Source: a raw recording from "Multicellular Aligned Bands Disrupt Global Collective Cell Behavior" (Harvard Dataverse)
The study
The authors confine primary pig aortic valve interstitial cells to microcontact-printed circular collagen islands on soft polyacrylamide gels (about 20 kPa) and study how the cells behave as a group. Other experiments in the archive image untreated islands daily, or deplete calcium with EDTA.

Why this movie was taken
It is one of several time-lapses of single untreated islands, made to follow cells continuously for about a day. No stimulus is recorded; culture age at the start is unknown, and the cell type is inferred from the paper. Grey is phase contrast. Red is the authors' overlay, inferred to be propidium iodide (nuclei of dead cells), applied at the start; its brightness is uncalibrated, so fading does not show recovery or clearance. 50 frames, inferred 30 min apart (about 24.5 h); no clock or scale bar. The island is nominally 400 µm across, about 1 µm per pixel. The crop follows the island; black margins lie outside the camera field and may hide part of it. Grey was normalised frame by frame; abrupt whole-frame focus or shading changes are artefacts.

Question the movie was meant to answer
How do the arrangement, shape and movement of cells on a confined island behave over about a day, and where do dead cells appear?

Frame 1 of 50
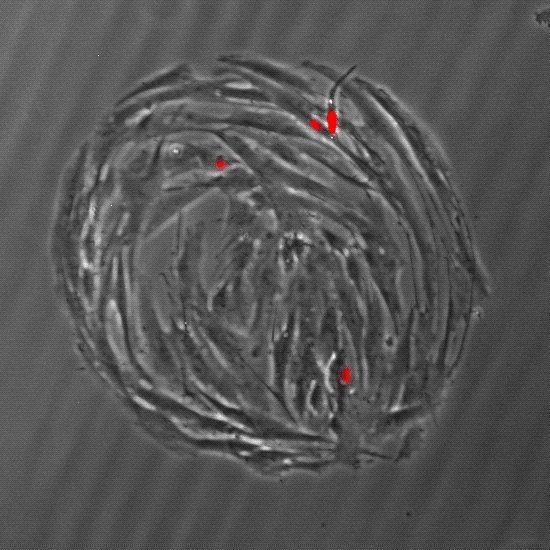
Valve interstitial cells are the fibroblast-like cells that maintain aortic valve matrix. When activated they become contractile myofibroblasts, pulling on the substrate through actomyosin and integrins and on neighbours through cadherin junctions. Here the collagen disc gives them adhesion and the bare gel around it gives almost none, so the group must balance its tension within a fixed boundary. In other confined spindle-cell cultures, edge cells align with the boundary and pass that orientation inward. A circle cannot be filled this way without orientation defects, where alignment breaks down. The movie follows whether this arrangement holds for a day and where cells die.

The island is already crowded and strongly patterned. Long, thin cells wrap around most of the rim in stacked arcs, suggesting circumferential tension, though phase contrast cannot measure force. Inside, order is weaker: broad, flat cells lie left of centre, while cells in the lower interior point toward the rim and meet its bundle nearly at right angles, beside a poorly structured stretch of edge. Propidium iodide marks four nuclei whose membranes have failed: a pair near the upper rim, where a thin process cuts across the ring, one in the upper interior, and one near the lower mismatch. Four are too few to link death to disorder, and these cells died before filming.

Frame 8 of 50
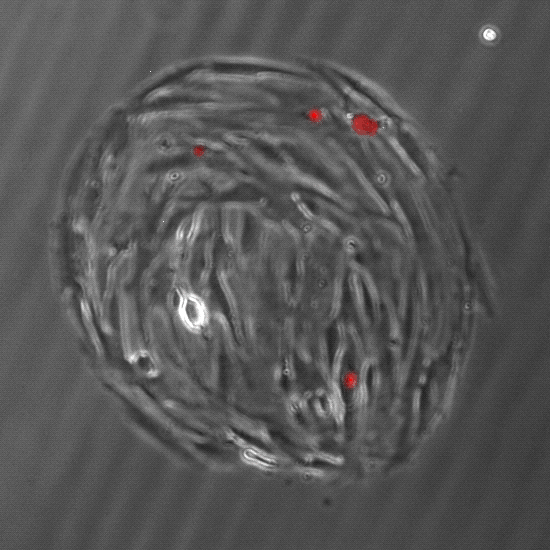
The island stays intact while its cells keep exchanging positions and changing shape. The interior cells left of centre, broad and flat at the start, now lie as narrow, roughly parallel strips. They meet the transverse cells above almost at right angles, so the mismatch between domains persists even as the upper rim becomes smoother; softer focus may exaggerate that smoothing.

Several cells round up and turn refractile late in the interval. One in the lower interior rounds, becomes two-lobed half an hour later, then flattens, probably a division: mitotic cells loosen their adhesions, split and respread. Another, left of centre, rounds and then elongates; division or transient detachment could explain it.

No new propidium iodide-positive nucleus appears. The upper-rim pair separates from about 15 to 45 µm, mostly in the first half hour, while the upper-interior nucleus moves about 20 µm the opposite way round the island. Living neighbours probably carry these dead cells, which suggests local sliding rather than whole-island rotation. The rim nucleus's signal also turns and broadens, perhaps from swelling or collapse, while the thin process attached to it shortens and blurs in the softer focus without clearly detaching.

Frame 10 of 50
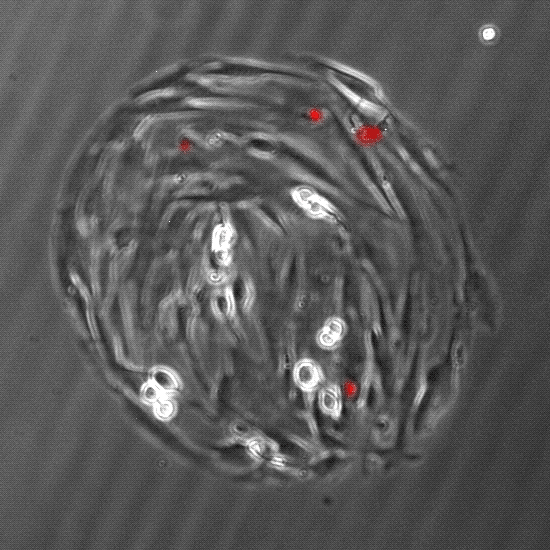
Cells at several separate sites let go of the spread state within half an hour, while the rim ring keeps its alignment. The cell left of centre probably rounds fully first, tethered at both ends by thin strands like the retraction fibres mitotic cells leave behind. By the current frame, round or lobed refractile bodies also sit beneath the transverse domain, at the lower-left inner rim and in the lower interior. Sharper focus may add brightness, but not these shapes.

Paired lobes in the lower interior fit late division, though chance clustering in crowded cultures is possible. The three-body cluster at the inner rim and the lobed column left of centre are harder to explain by one division; neighbouring divisions, detachment or blebbing could produce them. None is propidium iodide-positive, so membranes have probably not failed, but early apoptosis remains possible.

Just outside the dead rim nucleus, a living, rim-aligned spindle swells and turns refractile, so it too is partly releasing its hold. The dead cell's own thin processes persist faintly at either end of its nucleus.

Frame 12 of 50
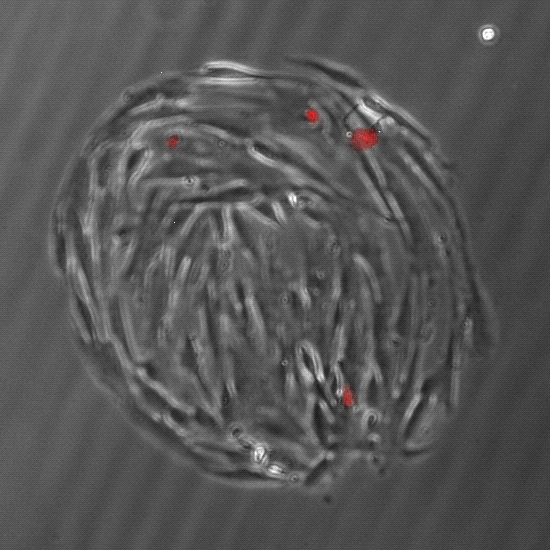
Most of the cells that had let go now leave no rounded bodies behind, fitting brief rounding followed by respreading. The best case for division is in the lower interior: a single round cell becomes two-lobed, then narrow spindles lie in its place, as expected when daughters re-form adhesions. Left of centre the events are staggered: the upper lobed body flattens first while cells just below round into a pair, so that column was probably neighbouring cells acting in succession. At the upper rim, the swollen spindle beside the dead nucleus rounds fully and half an hour later is replaced by narrow, bright-edged spindles, possibly a division although no doublet is caught. The three-body cluster at the inner rim disappears within half an hour among rim-aligned spindles; respreading is likely, but shedding into the medium is possible. The body beneath the transverse domain instead shrinks to bright granules, so blebbing or fragmentation remains possible there.

No new propidium iodide-positive nucleus appears, arguing against mass lysis. The respread cells follow local alignment, and the cells fanning from the transverse domain preserve the mismatch. The lower dead nucleus lengthens along its neighbours, probably squeezed between them.

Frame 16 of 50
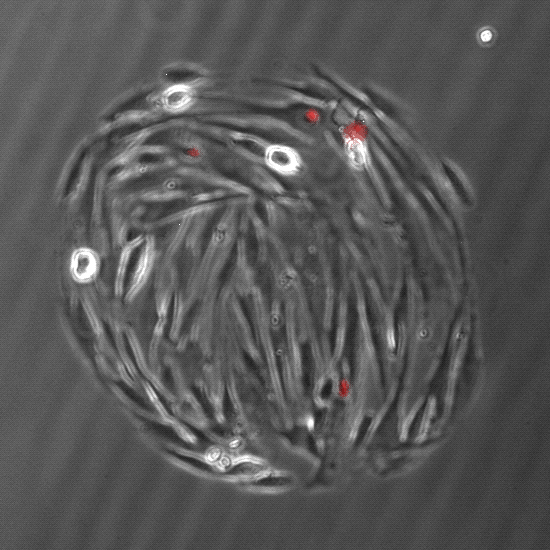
Cells are dividing at several sites, and the rim and domain pattern holds around them. The sequence is now clear enough to favour mitosis over detachment. At the upper rim, a swollen spindle becomes a bright doublet within half an hour, and half an hour later rim-aligned spindles occupy its place. In the upper-left interior and lower interior, cells first round, then become lobed, then flatten. Mitotic cells release most adhesions and stiffen their cortex; here respreading probably follows the neighbours' alignment. The left-rim and transverse-domain cells rounding now were swollen spindles half an hour ago, probably entering mitosis. The lobed body beside the dead rim nucleus remains ambiguous.

The small round bodies at the lower-left rim persist for two hours without respreading, so they may be blebs, fragments or loosely attached cells. Propidium iodide marks no new nucleus. The upper-interior nucleus moves about 20 µm toward an almost stationary upper-rim nucleus, supporting local sliding, while transverse cells now converge toward the fan's apex.

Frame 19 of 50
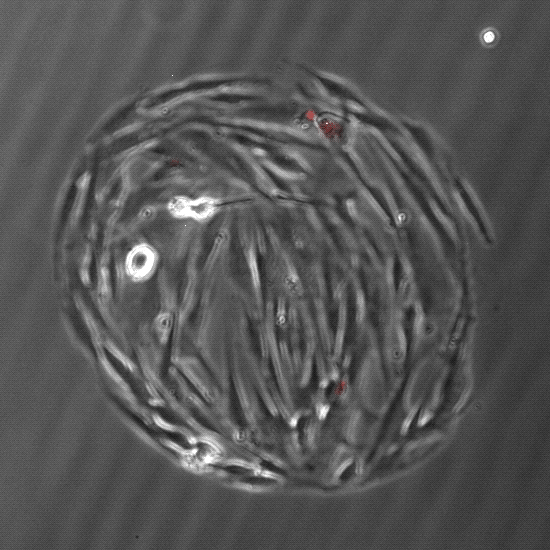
Three of the cells that rounded earlier complete what is very likely mitosis, strengthening the case for proliferation over detachment. The upper-rim and left-rim cells become two-lobed within half an hour and flatten into rim-aligned spindles half an hour later; the transverse-domain cell gives way to parallel spindles. The left-of-centre spindle rounds and stays round for about an hour, perhaps before anaphase. Just above it, another swollen spindle becomes two-lobed within half an hour, still tethered by a thin strand toward the fan's apex. Such adhesive memory could help daughters recover the local orientation. A cell near the bottom of the fan is round for only one frame and then gives way to spindles, so either fast division or brief detachment fits.

The lobed body beside the dead rim nucleus vanishes among aligned spindles, so it probably respread.

No new propidium iodide-positive nucleus appears. The dead rim nucleus moves about 25 µm toward its nearly stationary partner, mostly in the last half hour, while the upper-interior nucleus reverses, again indicating local sliding. The bottom edge becomes a more continuous arc, although interior cells still meet it steeply.

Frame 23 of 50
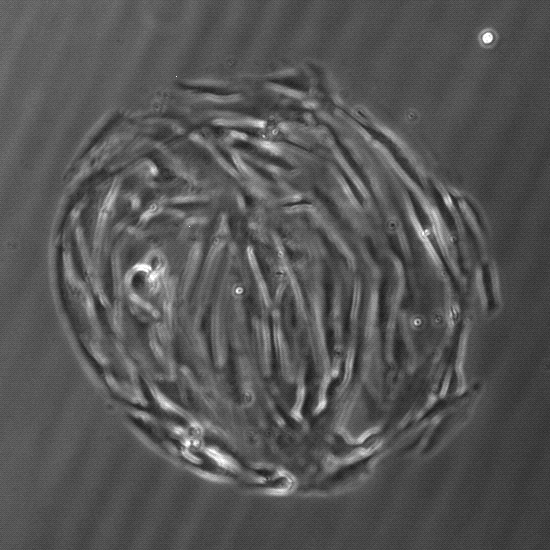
The rim stays cell-covered but becomes less continuous as its cells slide and divide. A spindle outside the right edge advances steadily clockwise, about 60 µm in two hours. Near the upper left, the smooth arc separates into offset bundles. Different traction or adhesion among neighbours probably explains this shearing better than whole-island rotation.

A lower-left rim cell rounds, forms a doublet along the rim, then is replaced by aligned spindles, strongly suggesting division along the local axis. The tethered two-lobed cell's division now looks doubtful: a single round body appears at the fan's apex half an hour later, as though the cell recoiled along its strand, although a different cell could have rounded. It vanishes after about an hour. The left-of-centre cell becomes irregular, then partly unfolds; slow division or blebbing both fit.

Propidium iodide signal is all but gone by frame 21 and absent from frame 22. Other islands of the same study lose theirs at the same frames, so this is a change in imaging or staining, not clearance, and later deaths cannot be judged from its absence.

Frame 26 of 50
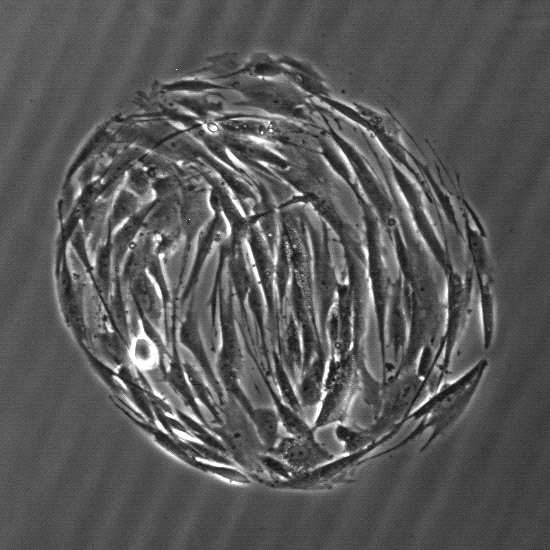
Division continues along the right rim, where a swollen spindle becomes a bright doublet within half an hour; half an hour later, rim-aligned spindles occupy its place. At the lower-left inner rim, another swollen spindle rounds but keeps a tapered tail, probably entering mitosis. The left-of-centre cell loses its curled, refractile body, leaving small bright remnants among spindles; respreading with some blebbing fits better than simple division.

The spindle outside the right edge advances another 40 µm or so clockwise, nearly meeting a cell tip pointing the other way, so sliding now narrows a break in the rim.

Sharper focus shows broad, polygonal cells where the fan meets the bottom rim, as expected where conflicting alignments leave no preferred axis. Several interior cells hold vesicles or droplets, perhaps from stress or engulfed debris. Four very faint propidium iodide traces return, at the upper rim, upper interior, upper-left interior and lower interior. They lie near where the four dead nuclei were last seen, so those cells were probably never cleared, and the upper-interior trace sits on a granular remnant that is probably the old dead rim cell carried inward.

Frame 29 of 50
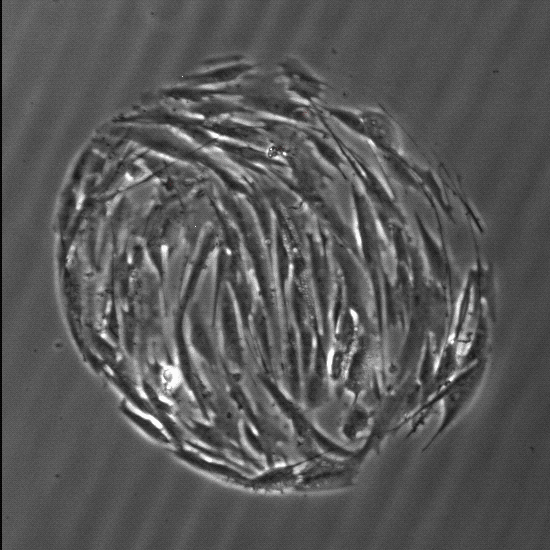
The rim keeps closing in one place and opening in others, as expected if cell-to-cell links remodel under uneven traction. The right-edge break is now bridged by overlapping spindles and a broad cell. Within that bridge, a cell swells into a refractile body and half an hour later narrow, bright-edged spindles lie in its place, so a division may have supplied some of the cover. The lower-right arc sharpens into an inward notch, where a long interior spindle now reaches the edge. Inward pulling or loss of local adhesion could explain it. At the upper rim, two spindle bundles part, leaving a shallow gap.

The thin process crossing the fan's apex disappears in the last half hour, probably by detaching or retracting. Transverse cells there now bend more gradually into the fan, so the mismatch is softening by local realignment.

The tailed cell at the lower-left inner rim turns irregular, contracts into a compact round body, then becomes granular after 1.5 hours without clear daughters, shifting about 35 µm in all. That weakens the earlier mitosis reading; blebbing or early apoptosis is possible. Faint propidium iodide persists near the upper rim, too weak to exclude new deaths.

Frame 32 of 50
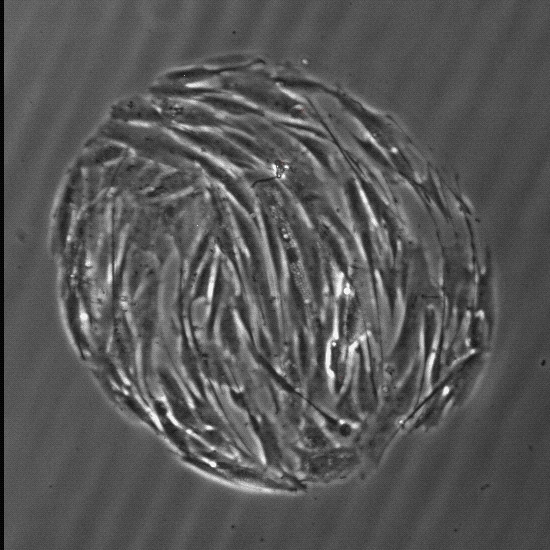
The rim ring is mending again, mainly because spindles slide until they overlap. The shallow gap at the upper rim persists for an hour, then is bridged within the last half hour by long cells forming one arc toward the right, while a step opens between bundles at the upper left. The lower-right notch grows shallower as a broad, flat cell spreads along the bottom. The long spindle no longer reaches the edge there: it thins to a thread whose tip meets a dark, round knob. A dark body already lay just above the spindle when the spindle still reached the edge, so the knob is probably part of another cell and not an anchored end.

The granular cell at the lower-left inner rim flattens first, and rim-aligned spindles then occupy its place, so respreading, perhaps after division, now fits better than apoptosis.

Short transverse cells at the upper left still meet the lengthwise cells steeply, so the softening I described is only local. Faint propidium iodide persists at the upper rim; the vesicle-filled interior cell stays spread.

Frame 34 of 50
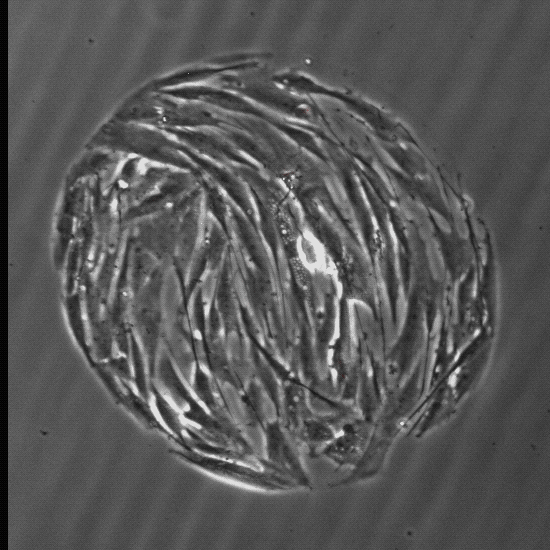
The island's weakest boundary is now at the bottom, where the broad, flat cell pulls its edge inward and a gap opens beside the long rim bundle within half an hour, then deepens. Its contracted, granular body suggests lost edge adhesion under tension. A neighbouring cell stretches a thin sheet along the rim toward the gap, while the upper-left step closes into one arc, so breakage and repair continue together.

Right of centre, a cell next to the vesicle-filled one abruptly swells into a haloed oval, still joined to a long refractile tail. Partial release of adhesion fits, perhaps before mitosis; a contracting or lifting cell would look similar. At the transverse domain, cells turn refractile in succession, first one spindle, then several, so the mismatch remains active.

The dark knob blurs for half an hour as the granular body contracts around it, then is plain again in the same place, now clear of the spindle's thread. It therefore belongs to the contracting cell or a neighbour there, not to that spindle. Faint propidium iodide traces show no clear new death.

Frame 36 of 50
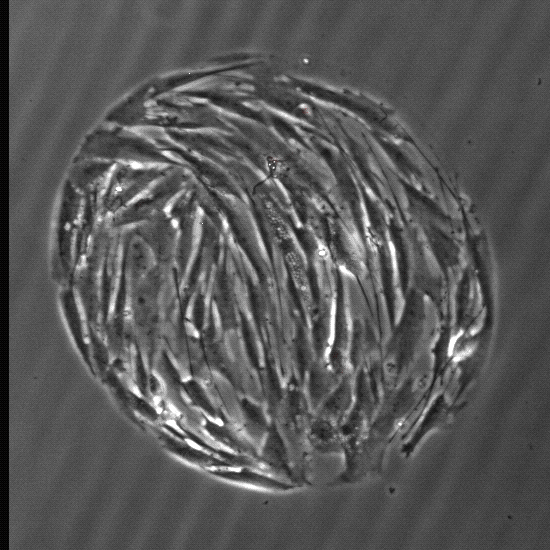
Rounding cells respread quickly while tension keeps remodelling the weak bottom edge. At the lower-left inner rim, refractile spindles give way to a two-lobed body within half an hour, then to flattened cells with bright remnants, probably a division along the rim. The transverse domain's refractile cells are replaced by one many-lobed cluster, then by thin spindles; neighbouring divisions or blebbing both fit. The haloed oval right of centre collapses into narrow refractile bodies and leaves a small bead, so it respread; no clear doublet confirms mitosis.

The long dark spindle crossing the lower interior probably releases its upper end: only a short, thick transverse piece remains half an hour later, then that too disappears. Below it, the bottom gap widens from a wedge into a squared opening, suggesting continued inward pull, while a lower-right rim spindle slides about 20 µm toward it. Propidium iodide shows no new death.

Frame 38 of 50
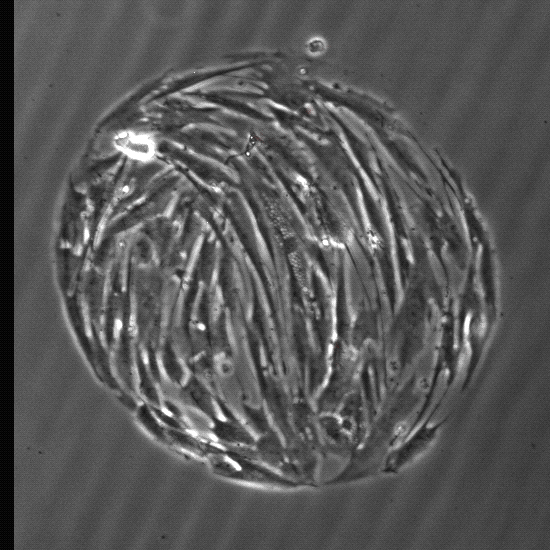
The weak bottom edge is repairing: within the first half hour the lower-right rim spindle pushes its tip about 20 µm along the boundary, and thin cell margins enclose the squared opening, which then shrinks to a small, pale wedge. Spreading now probably outpaces the inward pull I described. On the right rim, refractile cells narrow into aligned spindles; the brief two-part shape permits division but does not prove it.

At the upper left, a broad transverse cell swells into a haloed oval, then condenses into a very bright body with a small side lobe. Mitotic rounding fits best, but contraction, blebbing or an overlapping neighbour could look similar.

A granular remnant with faint propidium iodide slides about 25 µm toward the upper left while the upper-rim trace hardly moves. The direction matches a slow counterclockwise drift of the whole interior, roughly a degree each half hour, past an almost fixed rim, so living neighbours probably carry dead material along as they shear. A round body newly outside the upper rim may be a shed or drifting cell; its origin and viability are unclear.

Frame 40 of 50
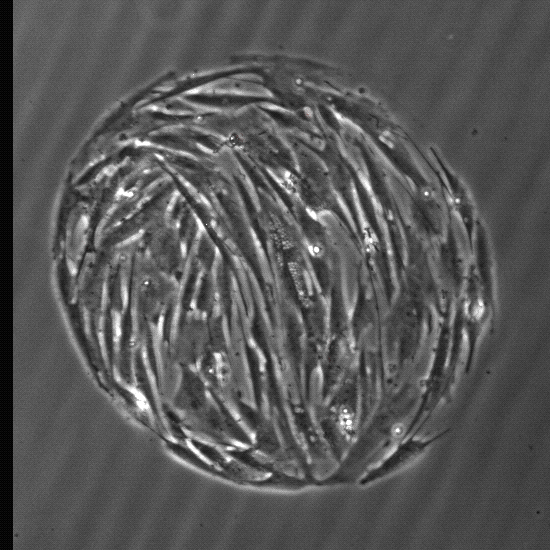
The upper-left transverse cell very likely completes mitosis: its bright body becomes two-lobed within half an hour, then gives way to narrow spindles half an hour later. These continue the transverse arc that bends into the fan, as expected if daughters respread along their neighbours, so division does not erase the local pattern.

The rim keeps closing by cell spreading. A thin process extends about 55 µm across the break at the upper rim over the hour. The lower-right spindle's tip advances another 25–30 µm while its tail stays nearly fixed, and the pale bottom wedge shrinks further. Just above it, a star-shaped, retracted-looking cell becomes a cluster of refractile granules; blebbing or early apoptosis is possible.

Right of centre, a broad, blunt-ended cell replaces the long refractile tail, which fits respreading. The round body outside the rim is gone by frame 39, so it was probably loose. A rounded body appears on the right rim, perhaps entering mitosis. Propidium iodide shows no clear new death.

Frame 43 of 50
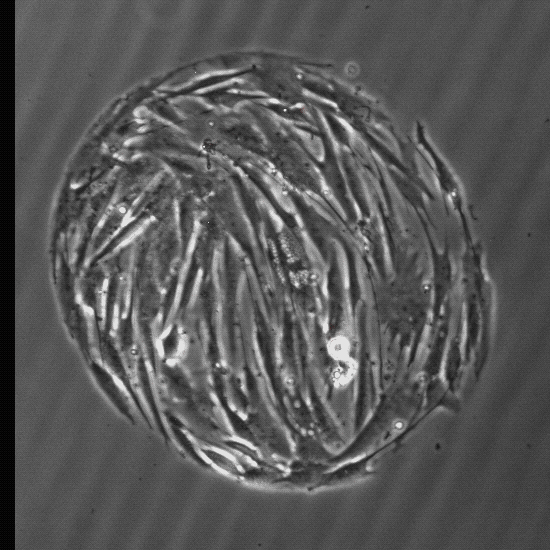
The interior keeps turning over by rounding and respreading while the bottom rim heals. At the fan's apex, the long dark spindle crossing it is replaced within half an hour by a single bright, round cell, which becomes two curled lobes half an hour later and then gives way to flattened spindles. That sequence fits mitosis with rapid respreading, and the fan's orientation survives it.

In the lower interior, the granular cluster persists and moves about 40 µm upward, ending against a newly rounded cell. Carriage by a living neighbour fits, but both could be parts of one blebbing cell. Left of it, another cell contracts into a haloed body, perhaps entering mitosis. The rounded right-rim body gives way to spindles without a visible doublet.

The lower-right spindle's leading tip advances roughly 40 µm, and overlapping cells cover the bottom wedge. Meanwhile, a spindle tip projects farther from the upper-right rim and a step opens at the lower left, so repair remains local. Propidium iodide shows no clear new death.

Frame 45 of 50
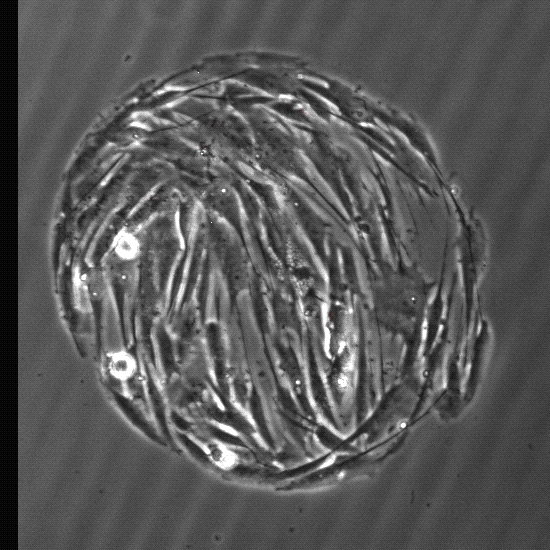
The island's interior cells are still dividing, and one pending case resolves: the haloed cell in the left lower interior becomes two nearly equal lobes within half an hour, then flattened spindles replace it, very likely mitosis with quick respreading along the fan. More cells follow. A bottom-left rim cell rounds and becomes unequally lobed half an hour later, so division is possible but unproven. In the last half hour, one cell left of centre and another at the lower-left inner rim round up, the first still trailing a strand along its former axis.

Right of these, the round cell above the granular cluster loses its shape and merges with it into one lobed body, then flattens, leaving refractile granules. Respreading with blebbing fits better than two normal daughters; apoptosis is not excluded.

Overlapping spindles replace the tip projecting from the upper-right rim with a continuous arc, while a step forms lower on the right edge and a smooth, thinly covered or bare patch widens inside it. Uneven pulling probably moves the weak points. Propidium iodide shows no clear new death.

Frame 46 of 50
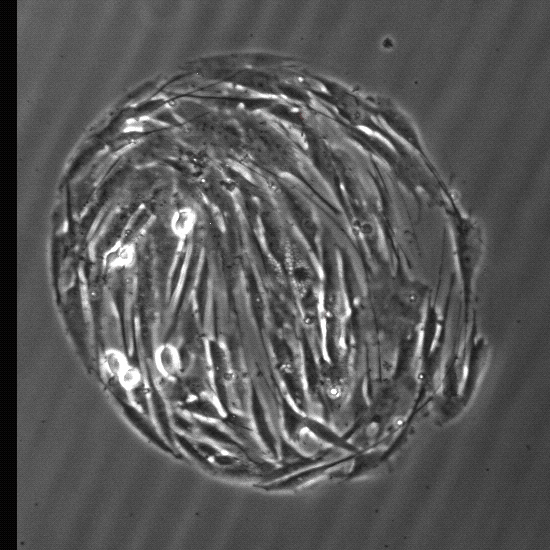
The island's interior cells are still cycling through rounding and respreading in a staggered way. The round cell at the lower-left inner rim becomes two nearly equal lobes within half an hour, lying roughly along the rim, so it is very likely dividing. The cell left of centre instead goes straight from round to a small, irregular body with strands along its former axis. Fast division and early respreading fit, but no clear doublet shows that it divided. The unequally lobed bottom-left rim cell flattens among rim-aligned spindles, leaving bright granules, so its division remains unproven.

Two more cells round up: one near the fan's apex, still drawn out into a refractile tail, and one in the left lower interior. Both are probably entering mitosis, though their oval, ring-like halos would also fit partial detachment.

The granular cluster shrinks to a compact remnant while neighbouring cells stay spread, so any damage there remains local. The thin or bare patch and the step at the right edge persist. Propidium iodide shows no clear new death.

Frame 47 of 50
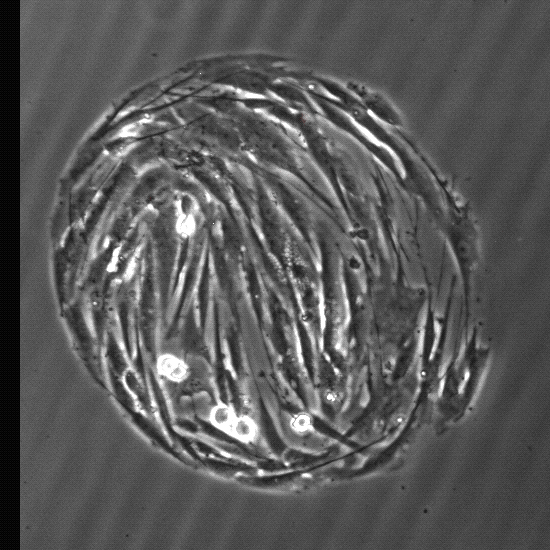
The island's interior cells are dividing close together in time, with no sign that one triggers another. The pair at the lower-left inner rim flattens within half an hour, leaving a curved refractile margin among rim-aligned spindles, which supports the division reading. The oval cell in the left lower interior becomes two tightly pressed lobes, so it was very likely in mitosis. A second, nearly equal pair appears to its right, where bright-edged spindles lay half an hour earlier; one fast division fits, but two neighbours rounding together could look the same. A smooth, thin sheet now lies between the pairs, probably a spread neighbour exposed as they drew in.

The fan-apex cell becomes a compact body below a dimmer oval, too unequal to call division. The irregular cell left of centre now gives way to narrow strips along the local axis, fitting respreading. Another cell rounds near the bottom rim. The granular remnant and right-edge patch persist, and propidium iodide shows no clear new death.

